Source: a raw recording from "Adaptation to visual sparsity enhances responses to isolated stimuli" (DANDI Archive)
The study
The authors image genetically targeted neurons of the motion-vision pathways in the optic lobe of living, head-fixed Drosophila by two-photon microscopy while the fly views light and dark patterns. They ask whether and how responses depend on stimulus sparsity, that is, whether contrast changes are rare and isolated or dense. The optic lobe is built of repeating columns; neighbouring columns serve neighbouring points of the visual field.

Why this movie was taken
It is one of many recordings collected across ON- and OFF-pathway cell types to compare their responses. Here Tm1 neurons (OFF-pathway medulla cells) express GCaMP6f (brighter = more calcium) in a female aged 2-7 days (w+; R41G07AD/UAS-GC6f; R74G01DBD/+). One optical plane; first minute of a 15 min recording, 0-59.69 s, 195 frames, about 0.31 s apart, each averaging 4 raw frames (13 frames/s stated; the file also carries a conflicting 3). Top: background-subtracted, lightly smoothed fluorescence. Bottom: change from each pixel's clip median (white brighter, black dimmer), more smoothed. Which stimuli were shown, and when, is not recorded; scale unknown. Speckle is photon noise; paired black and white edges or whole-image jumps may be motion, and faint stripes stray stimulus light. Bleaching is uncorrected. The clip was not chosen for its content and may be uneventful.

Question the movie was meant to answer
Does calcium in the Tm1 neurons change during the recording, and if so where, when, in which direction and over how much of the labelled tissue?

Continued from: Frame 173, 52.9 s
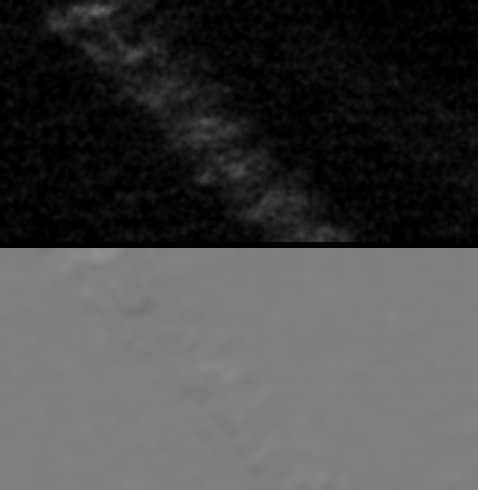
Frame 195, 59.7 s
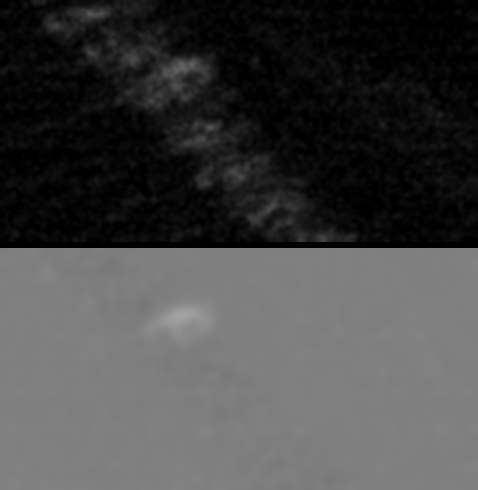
Tm1 neurons have responded twice more: a weak, patchy sweep, then calcium confined to one site as the clip ends. After rest from 52.9 s, the far end rose faintly at 56.0 s. At 56.3 s one mid-band clump loaded to about two and a half times its resting signal, with a weaker rise nearer the far end, while the arbor between barely changed. At 56.6 s the next two columns toward the cut-off end loaded as well, and the cut-off end clump peaked at 56.9 s as the others fell. Flank fibres followed, the one meeting the mid-band clump peaking before the one meeting its neighbour, consistent with calcium in the cells' own fibres. The band was quiet at 58.5 s. Now a site between mid-band and the far end, at rest moments ago, is loaded almost alone, mainly on the side away from the fibres, perhaps one arbor within a multi-column clump.

The sweep's order fits a dark edge arriving from the far end, and it began about 24.3 s after the one at 31.7 s, supporting the repeating schedule; the columns it drove most differed between the two. The present response is probably a local darkening acting through its own L2 input. It had no counterpart near 35.4 s, so local stimuli, or the cells' responses to them, vary.

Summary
Tm1 neurons report local darkening. From other work, L2 feeds the OFF pathway, Tm1 terminals contact T5 dendrites in the first lobula layer (PMC6338461), and Tm1 responds transiently (PMC7069908). Here GCaMP6f shows a band of about seven Tm1 clumps as largely independent channels that load and lose half their calcium within 0.3-0.6 s after strong sweeps, repeatedly returning to a similar baseline.

Activity began weak and patchy (0.6-3.1 s), then strong in a few columns (4.6-7.1 s). From 7.4 s, broad responses came about every 6 s, alternating in direction. Calcium swept from the far end toward the cut-off end strongly at 19.4-20.0 and 43.7-44.3 s, and less strongly at 7.4-8.0, 31.7-32.6 and 56.0-56.9 s. It swept in reverse strongly at 24.9-25.5 and 49.2-49.8 s and weakly at 12.9-13.5 s; at 37.5 s only one column responded clearly. The whole pattern repeats after about 24.3 s. Dark edges moving in both directions are the likeliest cause. One or a few columns also responded at 9.5, 10.8-11.7, 20.6-22.8, 26.2-28.3, 45.2-46.2, 51.4-51.7 and 59.7 s. Rest between responses, longest from about 38.5 to 43.4 s, suggests little spontaneous activity.

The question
Yes, Tm1 calcium changes, clearly and repeatedly. The changes are increases from rest followed by decay to baseline; no convincing drop below rest and no clear bleaching appeared. Their extent ranges from part of one clump (59.7 s) to nearly the whole band, recruited in sequence. Signal rose by at least three- to eightfold of rest in most clumps during the strong sweeps (the brightest parts are clipped by the display) and mostly by less than threefold in the weaker ones. The frames at 0.0 and 16.0 s show near rest, 24.9 s a wave's leading edge, and 44.6 s a wave unloading. Motion contributes mottling, most in the first 10 s and near 37-38 s, but cannot explain large, one-signed, column-specific rises. The movie answers when, where and in which direction clearly, but the study's question about sparsity only partly, because the stimuli and their timing are unknown.

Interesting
1. The broad responses are very probably stimulus-driven. In the first minute of a recording from another fly, ON-pathway Mi1 neurons respond broadly at the same nine times (about 7.4, 13.2, 19.7, 25.5, 31.7, 37.5, 44.0, 49.8 and 56.3 s), also alternating in order. Confidence is high for the shared schedule. Because the reversed order recruits Tm1 strongly too, local OFF drive without strong direction preference explains it better than fixed column delays. Test: present logged edges in both directions, sample faster, and compare unclipped peaks per column.

2. Tm1 alternates strong and weak pairs of sweeps, whereas Mi1 varies much less. Perhaps half the passes carry little darkening for these columns. The local reloads after strong sweeps recur in the same part of the band but differ in size, from changing local stimuli, adaptation or behavioural state. Confidence is moderate for the pattern, low for the cause. Test: present bright and dark edges separately, and identical sparse stimuli after an edge and after a blank, while tracking walking.

3. Flank fibres brightened in the same order as the columns they meet in both directions, and one ends in a knob on a mid-band arbor that loaded and dimmed with it (19.7-20.0 and 49.5-49.8 s). Calcium probably enters axons as well as arbors. Confidence is moderate, since small shifts contribute. Test: volumetric imaging with a calcium-insensitive red marker and single-cell labelling.

